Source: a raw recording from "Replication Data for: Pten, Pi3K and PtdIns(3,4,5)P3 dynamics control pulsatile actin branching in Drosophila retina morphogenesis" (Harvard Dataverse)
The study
The authors film living Drosophila retinas (pupal, inferred; exact age not recorded) by confocal microscopy. They compare wild-type eyes with eyes altered in Pten, Pi3K or Rac, using reporters of junctions, F-actin, myosin II and signalling molecules.

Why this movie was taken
It is one of several recordings of eyes mutant for both Rac1 and Rac2 (EGUF method), collected alongside wild-type eyes with the same reporter. Grey is Utrophin::GFP, which reports F-actin. There is one panel, a face-on view of many ommatidia; no structures are labelled. 60 frames, 60 s apart, cover 0 to 59 min; time 0 is the first deposited frame, not a developmental stage. Listed scale 0.111 µm per pixel, but the frames shown are downscaled. No stimulus is recorded. The authors aligned, smoothed and projected the z stacks and corrected drift, so depth is lost and black margins are padding. The eye is curved and the imaged slab thin: dark bands, changes in visible area or overall fading can reflect focus drift or bleaching, and sudden whole-field jumps are probably movement. Brightness cannot be compared between movies.

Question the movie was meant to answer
How is F-actin distributed in a retina lacking normal Rac1 and Rac2, and does it change over about an hour?

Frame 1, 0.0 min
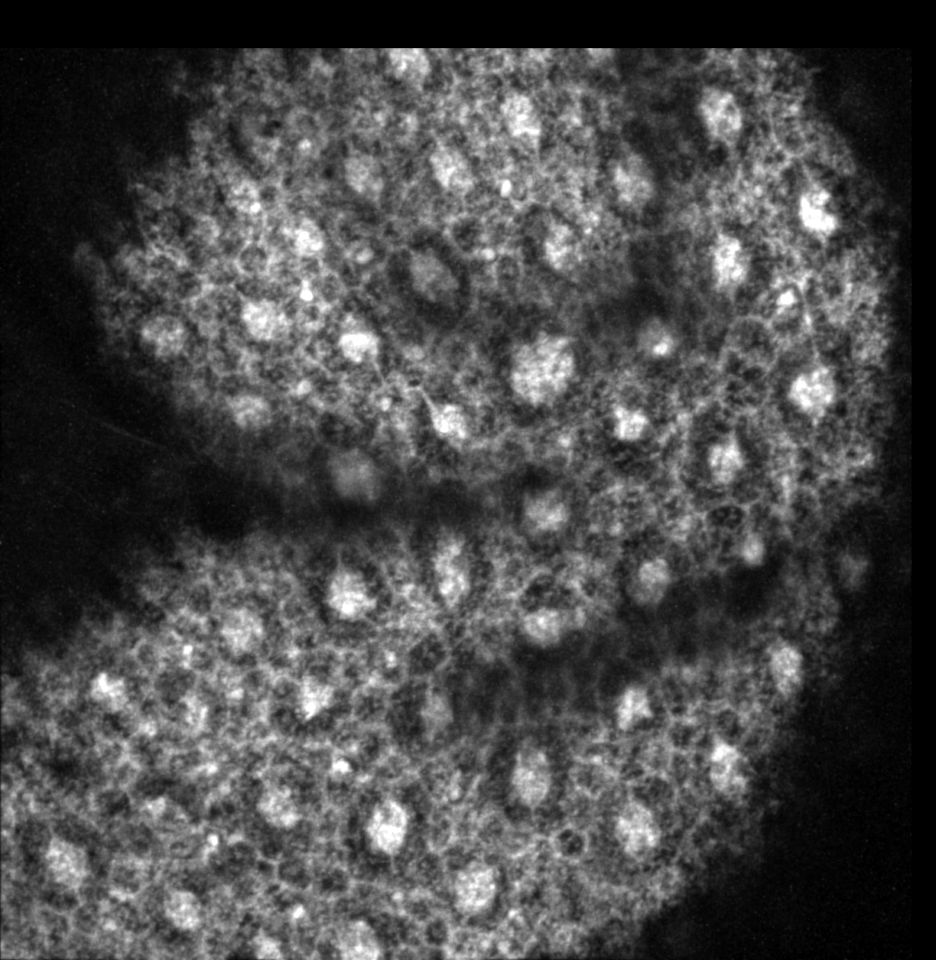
This is a fly retina, an epithelium built from repeated ommatidia. In wild-type pupal eyes, four cone cells sit over the photoreceptors, two primary pigment cells wrap them, and a lattice of narrow secondary and tertiary pigment cells and bristles separates neighbouring units. Their shapes depend on actin at apical contacts: Rac GTPases promote branched actin through SCAR/WAVE and Arp2/3, which helps contacts expand, while myosin II shortens them. The EGUF method makes the eye largely mutant for Rac1 and Rac2, so the movie asks where F-actin goes, and whether it still remodels, when this input is impaired.

At the start, the retina still forms discrete F-actin-rich clusters, which are probably ommatidial cores of cone cell and photoreceptor apices, though no marker identifies the cells. Low-actin rings surround several cores, matching the primary pigment cells that show the same way in the wild-type eyes of this dataset. Thin actin-rich strands leave some cores and cross these rings, so they are probably contacts between the two primaries. Outside the rings, Utrophin::GFP shows a mottled meshwork of small rounded outlines, and the cores vary in size and spacing without the regular hexagonal lattice of those wild-type eyes. The dark bands probably mark folds leaving the imaged slab, so they need not mean actin loss. One frame cannot separate failed patterning from a young stage.

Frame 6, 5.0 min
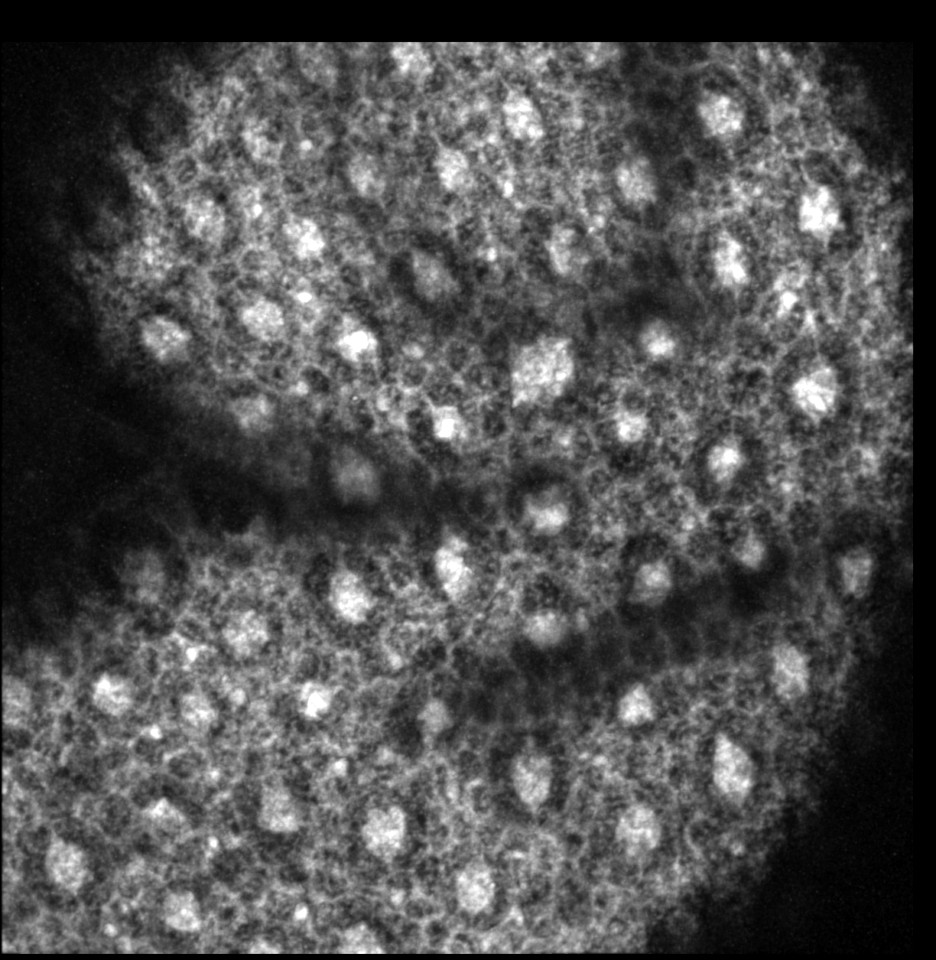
The ommatidial cores hold their F-actin while the fine actin between them turns over within minutes. Nearly every cluster keeps its position and rough size, including the unusually large one, so each is probably a stable assembly of cell apices rather than a passing actin burst. Around them, the grain of the meshwork changes from minute to minute, but it plays over rounded cell outlines that stay in place when the whole interval is considered. Actin therefore still assembles and disassembles on standing cells with Rac input impaired, perhaps through formins, residual Rac or Mtl, the third fly Rac.

The thin strands flicker but last. The two straight pieces reaching from a pair of neighbouring cores toward each other are fainter in some frames and still present at 5 min. Near the outer margin, a linear strand shortens within about two minutes to a bright segment, yet a fine line still joins it to its core. Straight lines fixed to one end of a core and crossing the low-actin ring fit contacts between primary pigment cells better than load-bearing cables.

Cores newly visible along the curved margins, with the rounded outlines less crisp elsewhere, fit a small focal shift better than new ommatidia forming.

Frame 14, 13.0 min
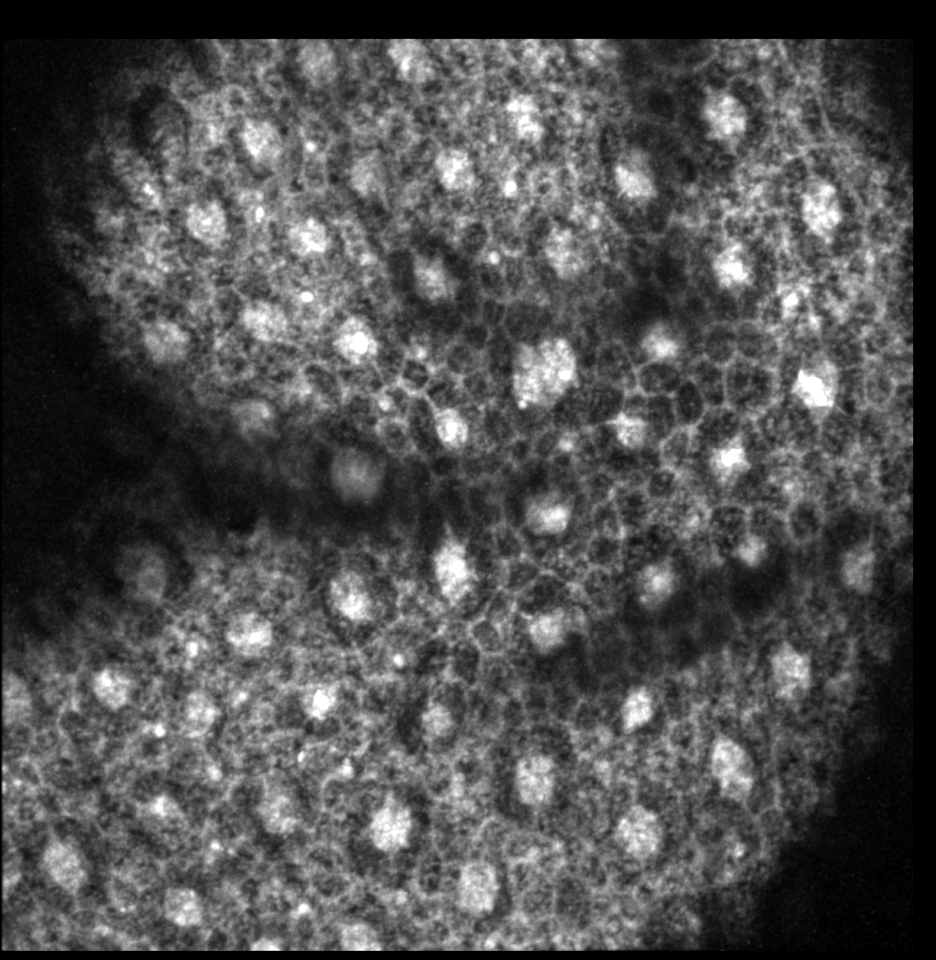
Between the central cores, F-actin now outlines whole cells. From about 10 min, and clearly by 12 to 13 min, the grainy meshwork gives way to thin polygonal borders around darker interiors, while the cores themselves keep their places and their F-actin. These cells may be losing actin across their apical surfaces while contact-associated actin remains; in wild-type retinas, medial and junctional actomyosin are dynamic pools. However, the neighbouring cells clear together in this curved region, and the visible part of the eye widens slowly over the same minutes, so a drift from the apical surface toward the junctions explains it better.

The exposed cells are small and fairly similar, several abreast between cores, with no single-file lattice. Primary cells do seem present: by 12 min an oval outline encloses the low-actin ring around one central core, and fine straight contacts cross such rings at the tips of other cores. In wild-type eyes two primaries enclose the cone cells by about 20 h after puparium formation, and the one-cell-wide lattice follows later [PMC3886913]. Wrapping without a resolved lattice fits either that intermediate stage or failed patterning.

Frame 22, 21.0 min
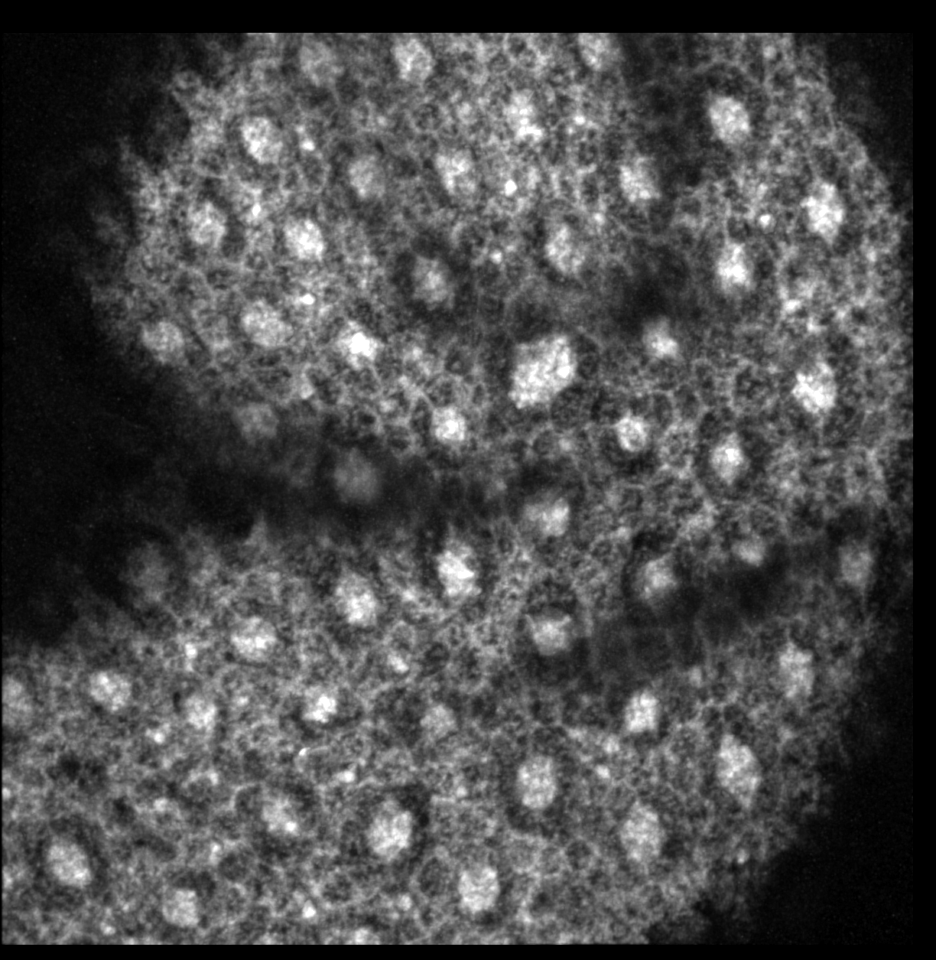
The surrounding cells again show grainy apical actin rather than clear outlines, and this probably reflects the level being imaged more than a change in the cells. Most of the polygonal borders between the central cores disappear in one step, between 13 and 14 min, as the visible retina loses about 6% of its area, and a mottled meshwork then prevails to 21 min. Cells clearing together over several minutes and reverting together within one are best explained by the slab moving back toward the apical surface. The same outlines persist faintly beneath the grain through these minutes, so the contacts were not dismantled.

The cores keep their positions and F-actin throughout, including the oversized one, so these assemblies are stable over 21 min. Several sit within actin-poor halos bounded by a thin outer line, with straight contacts at the tips of the core, as expected of paired primary pigment cells with little apical F-actin. The fine meshwork still reshuffles each minute, but no lattice emerges and no core visibly splits or fuses.

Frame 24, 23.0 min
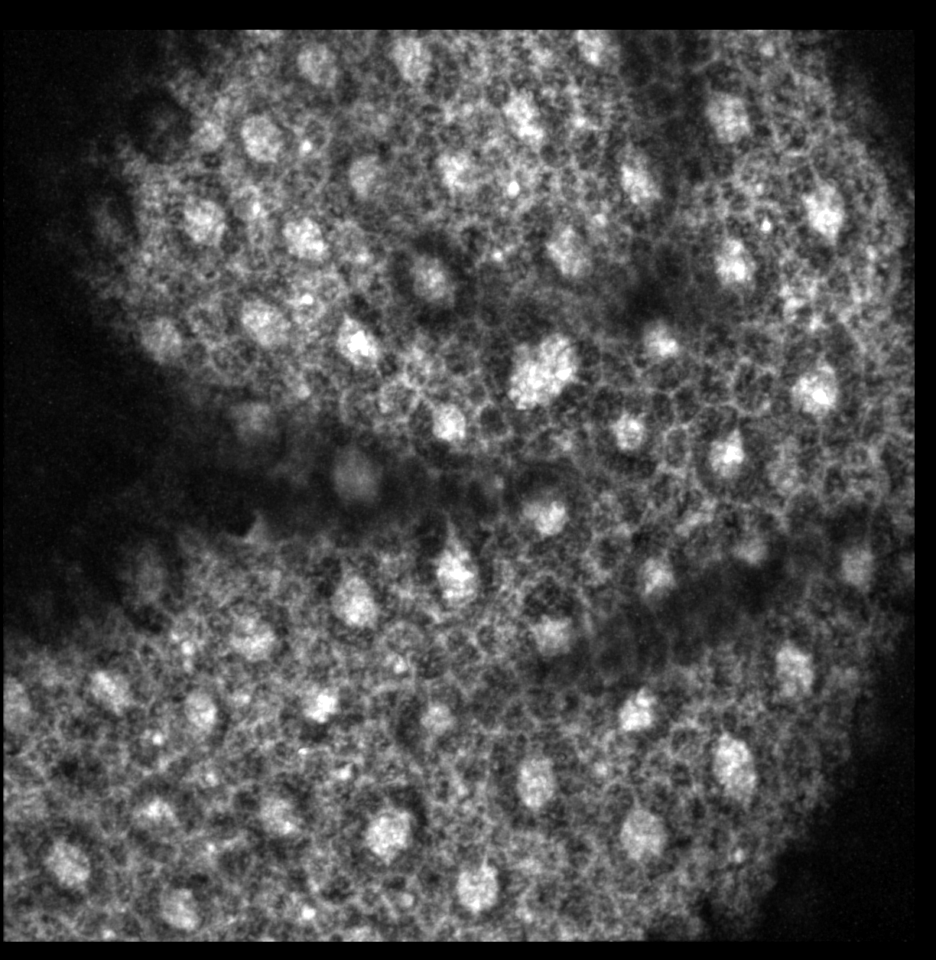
The cell outlines around the central cores are reappearing, which supports the idea that the contacts were there all along, just below the grainy apical actin. At 22 min a few rounded borders sharpen beside the cores, and by 23 min many adjoining cells form a connected net of polygonal contacts. Medial actin pulses can thin within minutes in other epithelia, but neighbouring cells often pulse out of step. Here they clear together in one patch while other regions stay grainy, so a small shift in imaged level across the curved eye remains the better explanation. Some interiors still carry speckled F-actin, so apical actin has not vanished.

The cores, including the oversized one, hold their positions and F-actin. Two or three taper into short actin-rich points, probably where the contact between the two primary pigment cells meets the cone cell group. The newly clear cells still lie several abreast, with no regular lattice.

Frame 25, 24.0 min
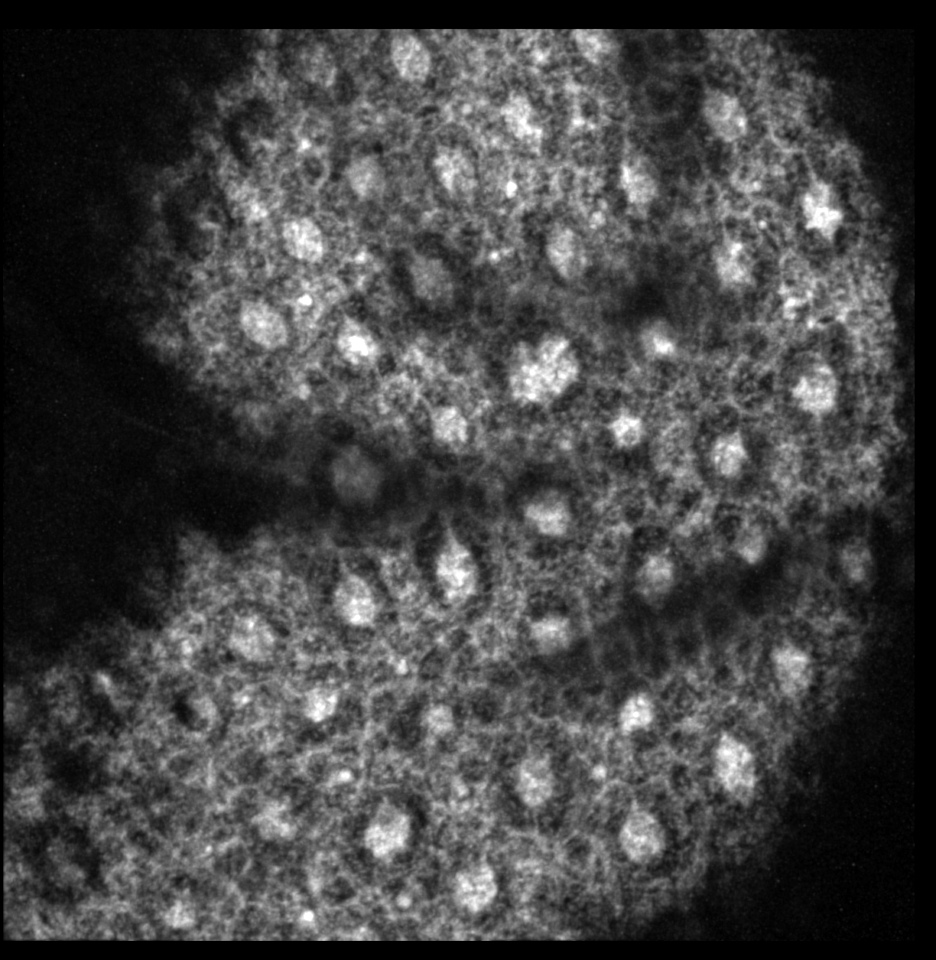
The retina itself probably changes little in this minute; the imaged level has moved back toward the apical surface. The polygonal contacts around the central cores give way again to grainy apical F-actin, while the visible retina loses about a tenth of its area and several cores along one curved margin fade together as that edge recedes. Losing so many cores at once, all on one side, fits a shift or tilt of the slab, not ommatidia dismantling their actin.

The fading is informative. Where some marginal cores were, dark patches remain with meshwork still around them, so core F-actin probably lies slightly deeper than the neighbouring cells' apical actin. The patches include the low-actin ring as well as the core, so primary cells and cone cells may be recessed together, though sideways movement could contribute. In a wild-type eye of this dataset, cores near the edge of the slab can likewise look dim while the lattice around them is still bright, so this layout need not come from Rac loss.

The central cores, including the oversized, lobed one, keep their positions and F-actin. A few still taper into thin actin-rich points, probably contacts between primaries, one near the opposite margin now more angular. No regular lattice emerges.

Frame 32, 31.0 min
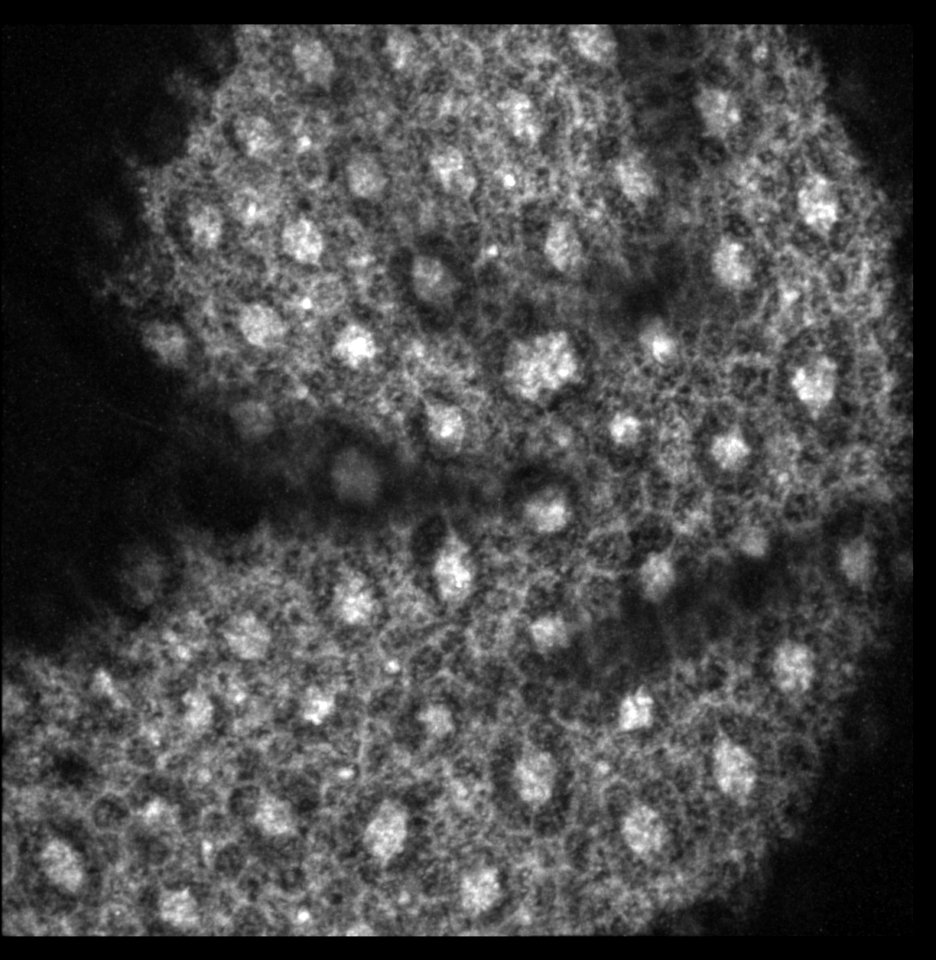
The marginal ommatidia have kept their F-actin clusters. Cores that were dim or missing at 24 min return along the same side between about 26 and 28 min and are clearer by 31 min, at least one of them inside a former dark patch. Recovery of several neighbours together, as more of that edge comes into view, supports a shift or tilt of the slab rather than actin dismantled and rebuilt. One small dark spot nearby stays empty throughout, so not every gap hides a core; its identity is unknown.

Rings of low F-actin stand out around several cores, including the oversized one, as they have since the start. They do not fill as the slab moves deeper, which fits primary pigment cells carrying little apical F-actin. Wild-type primaries also have only a sparse, patchy apical meshwork before about 30 h after puparium formation [PMC12848579], so low actin here does not require Rac loss.

Between the cores, the meshwork keeps reshuffling and partial polygonal contacts show in places, but no regular lattice forms. The oversized core remains one lobed cluster.

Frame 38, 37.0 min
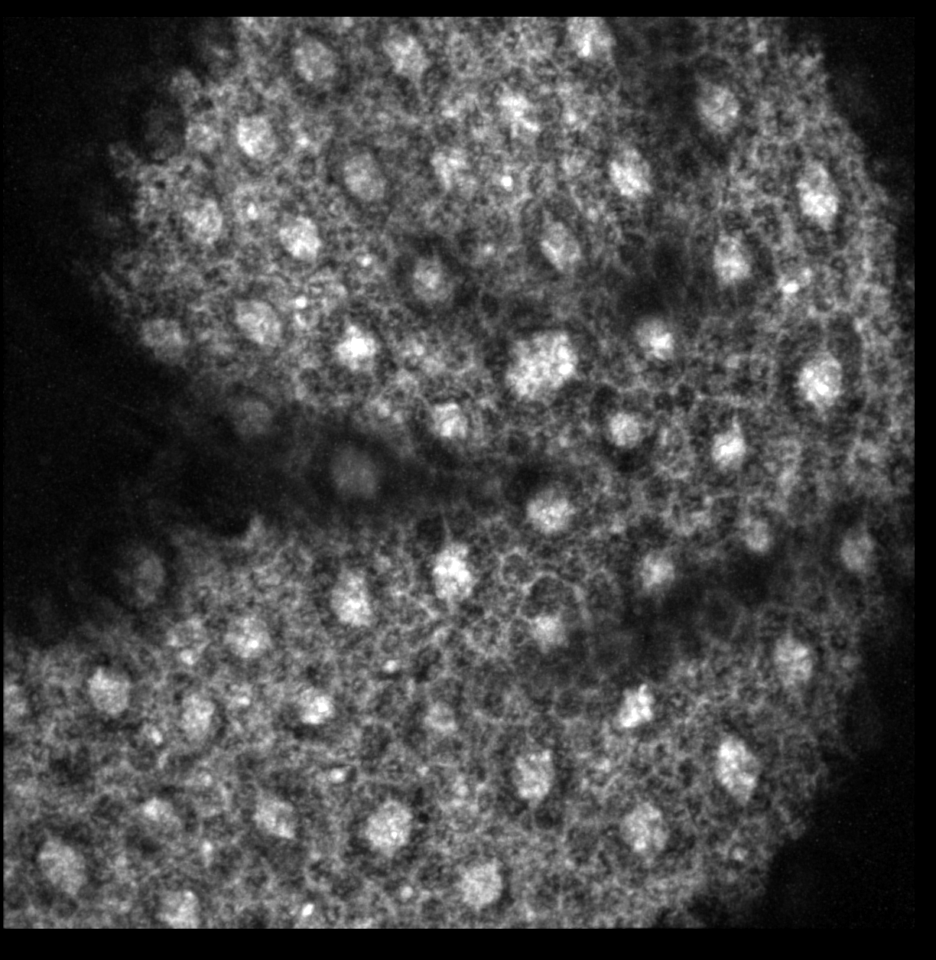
The cells hugging the ommatidial cores show their outer boundary more clearly, which strengthens their identification as primary pigment cells. Around a core near the outer margin, a thin F-actin outline becomes distinct by about 35 min and encloses an oval, actin-poor ring at 36 to 37 min; its neighbour shows a fainter version. A straight strand persisting for several minutes above one core, and others at the tips of nearby cores, cross such rings where the contact between two primaries lies in wild-type eyes. A pair of primaries is therefore the likeliest reading, although no junction marker confirms it.

Nearby cells also sharpen into small polygons from about 34 min, so a modest focal shift toward the contacts probably exposes these borders; they need not be newly assembled. On the opposite side, a fragmentary bright patch becomes a rounded core, probably by the same shift. A narrow dark slit edged by F-actin shows intermittently between central cores from about 31 min, possibly a shallow surface groove. Other cores, including the oversized one, stay put, and no regular lattice forms.

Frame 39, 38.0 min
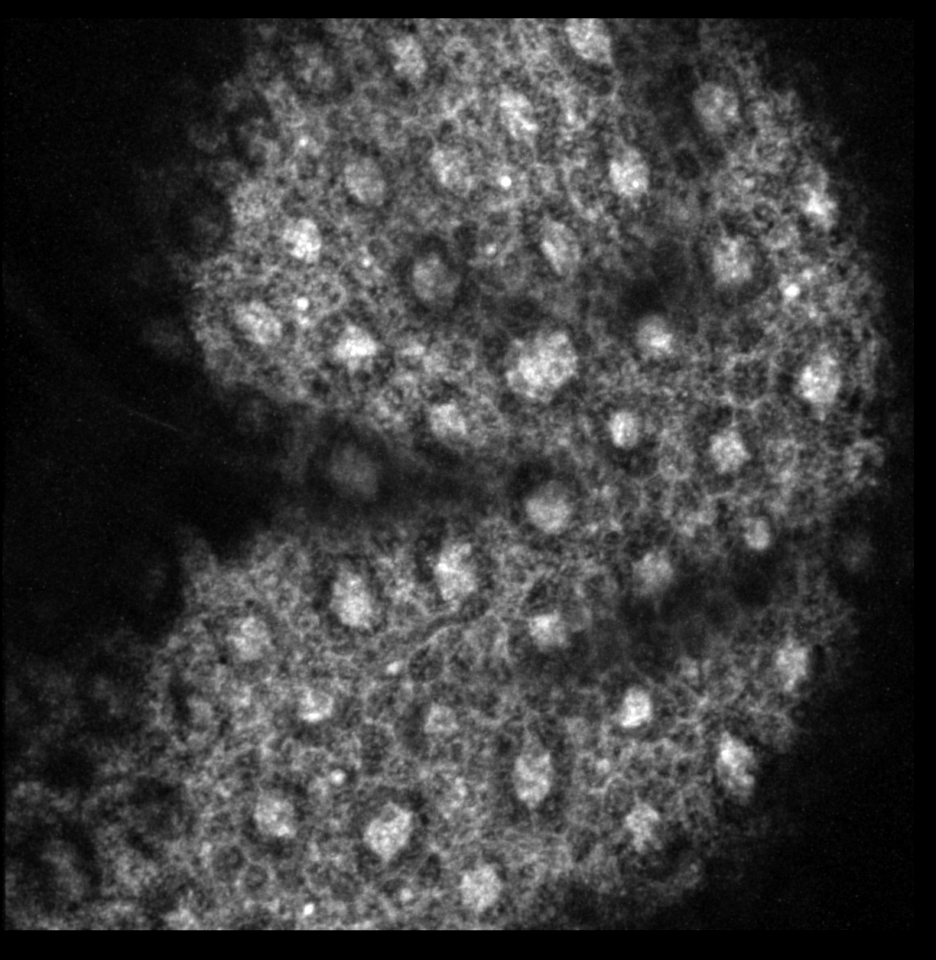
The ommatidia are probably unchanged in this minute; a curved eye is being sampled closer to its apical surface. The visible retina shrinks from several sides at once, by about 17% and most strongly along one margin, where at least four cores fade or vanish together while the central cores, including the oversized one, keep their positions and F-actin. Neighbours are unlikely to dismantle their actin in such a front, and a similar loss at 24 min was followed by recovery.

Near the receding edge, dark hollows replace some cores while meshwork persists around them, again suggesting that core F-actin lies below the surrounding apical actin. Several central halos also look darker, so recessed surfaces probably contribute alongside the primaries' sparse apical actin. The oval outline around the core near the opposite margin blurs, as expected if that contact lies deeper.

The narrow dark cleft bordered by F-actin between central cores, seen on and off for several minutes, is now sharper. That fits a shallow surface groove sampled nearer its rim. Small polygons still show in patches, without a regular lattice.

